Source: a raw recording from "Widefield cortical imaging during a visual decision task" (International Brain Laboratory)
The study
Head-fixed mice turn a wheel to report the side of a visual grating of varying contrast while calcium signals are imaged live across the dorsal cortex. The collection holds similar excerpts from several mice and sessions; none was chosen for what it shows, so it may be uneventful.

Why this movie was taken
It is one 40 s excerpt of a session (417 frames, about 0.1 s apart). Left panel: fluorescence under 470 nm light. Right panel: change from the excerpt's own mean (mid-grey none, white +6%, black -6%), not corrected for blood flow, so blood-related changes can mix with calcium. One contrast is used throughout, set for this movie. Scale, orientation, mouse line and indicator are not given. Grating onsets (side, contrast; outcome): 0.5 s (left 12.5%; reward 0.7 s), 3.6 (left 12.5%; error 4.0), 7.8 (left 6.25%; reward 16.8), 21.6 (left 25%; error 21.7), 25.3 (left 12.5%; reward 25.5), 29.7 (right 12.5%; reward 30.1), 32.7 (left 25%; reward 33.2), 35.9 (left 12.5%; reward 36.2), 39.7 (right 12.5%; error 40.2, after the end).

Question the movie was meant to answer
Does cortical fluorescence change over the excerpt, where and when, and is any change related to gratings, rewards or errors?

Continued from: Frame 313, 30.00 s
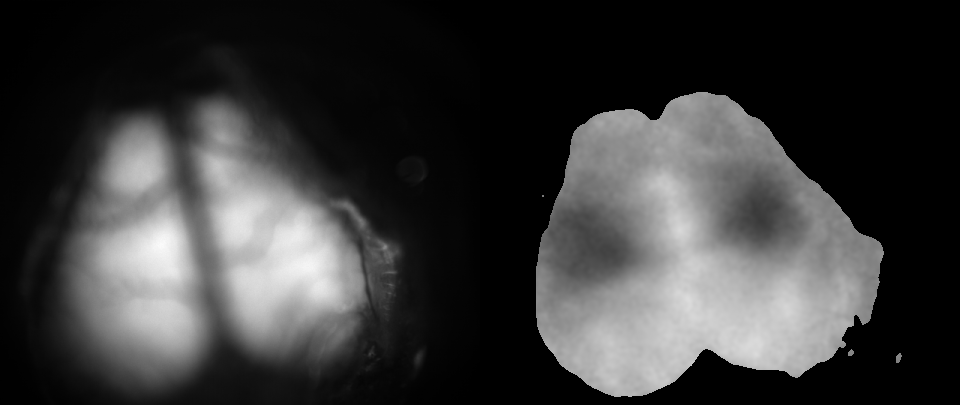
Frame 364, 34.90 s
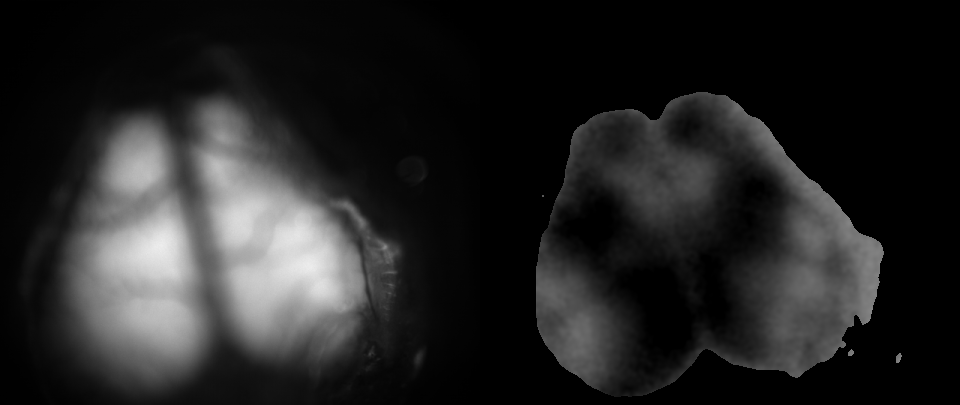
Frontolateral cortex fires around two rewarded trials, each time followed by a retrosplenial collapse, with a distinct lateral activation between them. At 30.38 s, 0.3 s after reward, the sinus flares along its length, probably a vascular change accompanying movement. At 30.77 s both frontolateral areas are bright, more strongly in one hemisphere, which fits licking. Retrosplenial cortex falls to about 7% below its mean at 31.35 s. The frontolateral areas have faded by 31.63 s, while the paired limb or trunk patches stay dark through 32.50 s. No sensorimotor burst follows this lick-like phase, so body movement does not reliably follow it.

At 32.50 s, 0.2 s before the grating, matching far-lateral patches brighten, flanking those dark ones. They probably include whisker somatosensory cortex, so a bout of whisking is plausible; the grating cannot be the cause.

The whole cortex lifts within 0.3 s of the grating and before reward, limb patches least, consistent with alerting and the rewarded wheel turn. Frontolateral cortex then peaks strongly in both hemispheres, 8 to 9% up, near 33.55 s. Retrosplenial cortex collapses by 34.04 s, about 8% below its mean, while frontolateral cortex remains active, so widespread silence is not required. By 34.90 s the low state reaches lateral sensorimotor cortex and the anterior lobes, probably mainly through reduced firing.

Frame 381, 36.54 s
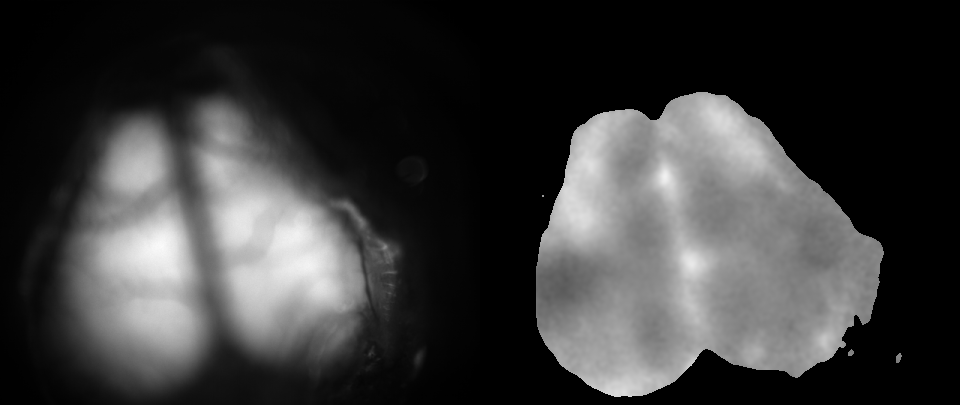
Retrosplenial cortex leaves its collapse first and sensorimotor cortex follows, again midline before lateral. By 35.19 s the midline region is near its mean, while the paired limb or trunk patches stay at least 6% below it. They partly recover by 35.48 s, then dim again with the anterior lobes by 35.77 s. Reversals this fast suggest changing firing more than blood.

Posterior cortex brightens on both sides by 35.96 s, only about 0.06 s after the left grating. It was already relatively bright beforehand, so a visual cause is unlikely. The patches mostly clear by 36.25 s, around reward. This lift is slower and weaker than after earlier gratings and fits the rewarded wheel turn and arousal.

Retrosplenial cortex dips briefly near 36.35 s, then by 36.54 s frontolateral cortex brightens in both hemispheres, more strongly in one, plausibly with licking, while a far-lateral area dims. The narrow midline strip and its two spots follow the sinus and its vein junctions and swing apart from the cortex beside them, so they are probably vascular.

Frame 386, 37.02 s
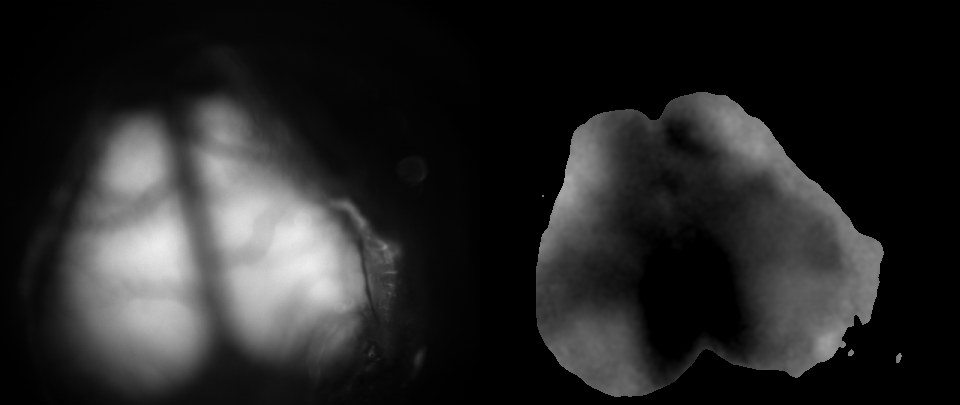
Posterior medial cortex, probably retrosplenial, collapses again as the frontolateral burst wanes, repeating the sequence seen after earlier bursts. Most cortex loses its activity first: it drops to around its mean by 36.63 s and slightly below by 36.73 s, and the two midline spots are gone within the first 0.1 s. The fall then concentrates medially, reaching at least 6% below the mean by 36.92 s in two matching bands flanking the sinus, and these merge across it by 37.02 s.

The sinus itself darkens last, and both sides fall together, which favours a synchronized drop in retrosplenial firing over sinus blood or sideways brain movement. Frontolateral and posterolateral cortex, the latter probably visual, stay nearest their means, so the silence is regional.

The collapse comes about 0.7 s after reward, but similar dips without an outcome suggest it follows the movement or licking bout, perhaps as a shift of cortical state.

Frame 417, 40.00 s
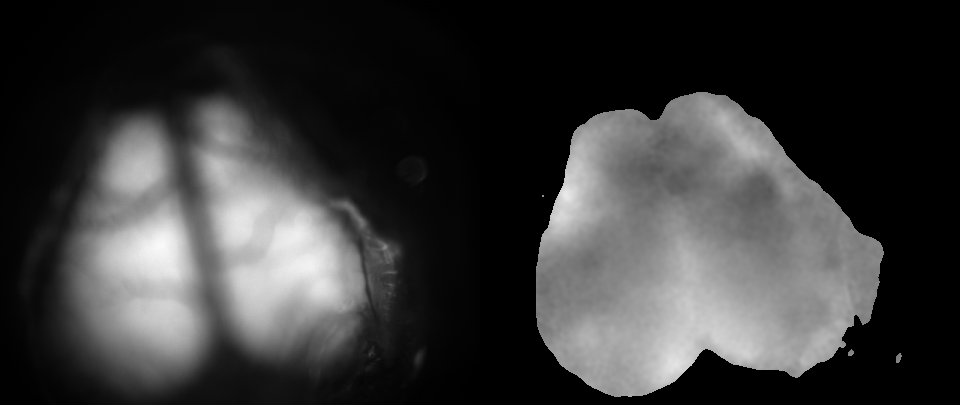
Low activity passes once more from retrosplenial to sensorimotor cortex. By 37.50 s the midline region has rebounded to about its mean or above, while the paired limb or trunk patches have fallen, in one hemisphere to at least 6% below. This swap within half a second fits changing firing. A second retrosplenial collapse at 38.17 s, about 6% below the mean on both sides, joins the still-dark patches and lifts by 38.4 s. The patches linger through 39.52 s, so delayed blood inflow or a quiet, still state may help sustain them. At 39.04 s both hemispheres are dim while a narrow strip along the sinus stays near its mean, which is probably vascular. No sensorimotor burst follows this frontolateral one.

By 40.00 s almost the whole cortex has lifted, most strongly in one frontolateral spot and the posterior midline. This comes 0.3 s after the right grating but 0.2 s before the error, as after seven of the eight earlier gratings. Lateral posterior cortex was already brightening before onset and no clear one-sided visual response appears, so trial-onset alerting or the start of the wheel turn is likelier. Across the excerpt, cortex-wide lifts are thus tied to trial onset, while the larger frontolateral and sensorimotor events follow probable movement and arousal more closely than gratings or errors.

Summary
Excitatory neurons across both dorsal hemispheres probably carry the calcium indicator, so fluorescence mostly tracks pooled firing and synaptic input, with blood signals mixed in. The cortex moved through recurring, largely bilateral states. Frontolateral cortex fired in bursts, probably with licking, orofacial or wheel movement, peaking near 1.45, 4.5, 9.1, 17.2, 26.25, 30.8, 33.55 and 36.5 s. Posterior medial cortex, probably retrosplenial, usually fell 4 to 8% below its mean 0.5 to 1 s after these peaks (10.00, 17.79, 34.04, 37.02 s; not after 26.25 s), but also collapsed without one (14.23, 22.69 s).

Sensorimotor cortex, probably limb or trunk somatosensory, fired in long events, about 10 to 11% up, around 11 to 12.7, 18.65 to 22 and 27 to 28 s. The same areas fell low between events, by about 10% at 29.71 s. Shifts within 0.1 to 0.3 s favour changes in firing; lingering lows may include delayed blood inflow. The image stayed in register, so sideways brain movement does not explain these changes, but the sinus and the spots where veins appear to join it flared separately, probably from venous blood.

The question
Yes, in part. Cortical fluorescence changes by up to about 10% or more in frontolateral, sensorimotor and retrosplenial cortex. Trial onset is the clearest link: the whole cortex lifted within about 0.4 s of eight of nine gratings, by 2 to 4% in most, more than expected by chance. The exception, 21.6 s, began in an already active state and gave an error within 0.1 s. The same onset lift appears in other excerpts of the dataset. It is bilateral, with no distinct one-sided visual response, so it fits the onset tone, alerting and the start of a wheel turn better than the grating image; weak contrasts could still hide a visual response. In other mice, such bilateral activity follows a grating only when movement follows [PMC8324299].

Frontolateral peaks followed all six rewards within 0.3 to 0.8 s, but also surrounded one error (4.0 s, starting just before it) and occurred with neither (9.13 s), so outcome is not required. The long sensorimotor events had no consistent link to gratings or outcomes. Movement and arousal fit best, but neither was recorded here, and nine onsets cannot separate tone, grating, wheel turn and outcome.

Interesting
1. Low and high activity often pass from retrosplenial to sensorimotor cortex, with an average lag of about 0.2 s and up to 0.5 s in single events (22.69 to 23.17, 37.02 to 37.50 s). This could be a travelling change of cortical state. I am fairly sure of the order in this excerpt; two other sessions of this mouse showed lags of only 0 to 0.1 s. Blood-corrected imaging with lagged correlations over whole sessions, plus video and pupil size, would test it.

2. Sensorimotor cortex was low just before eight of nine gratings, most sharply at 29.62 to 29.71 s, and lifted after onset. The task requires a still wheel for 0.4 to 0.7 s before each grating [PMC8137147], so the low may reflect stillness or shared inhibition. I am fairly sure the sharp drop is neural, less sure of its cause. Align many trials to wheel stillness, and record spikes in both hemispheres.

3. Retrosplenial cortex pauses often and briefly, dozens of times in 40 s, with irregular gaps of 0.3 to 3 s and no clear rhythm. The pauses form two matching patches beside the sinus and vary separately from the sinus itself, so I think they are neural. Calcium-independent 405 to 415 nm frames and retrosplenial electrodes, aligned to licking and breathing, would test this.

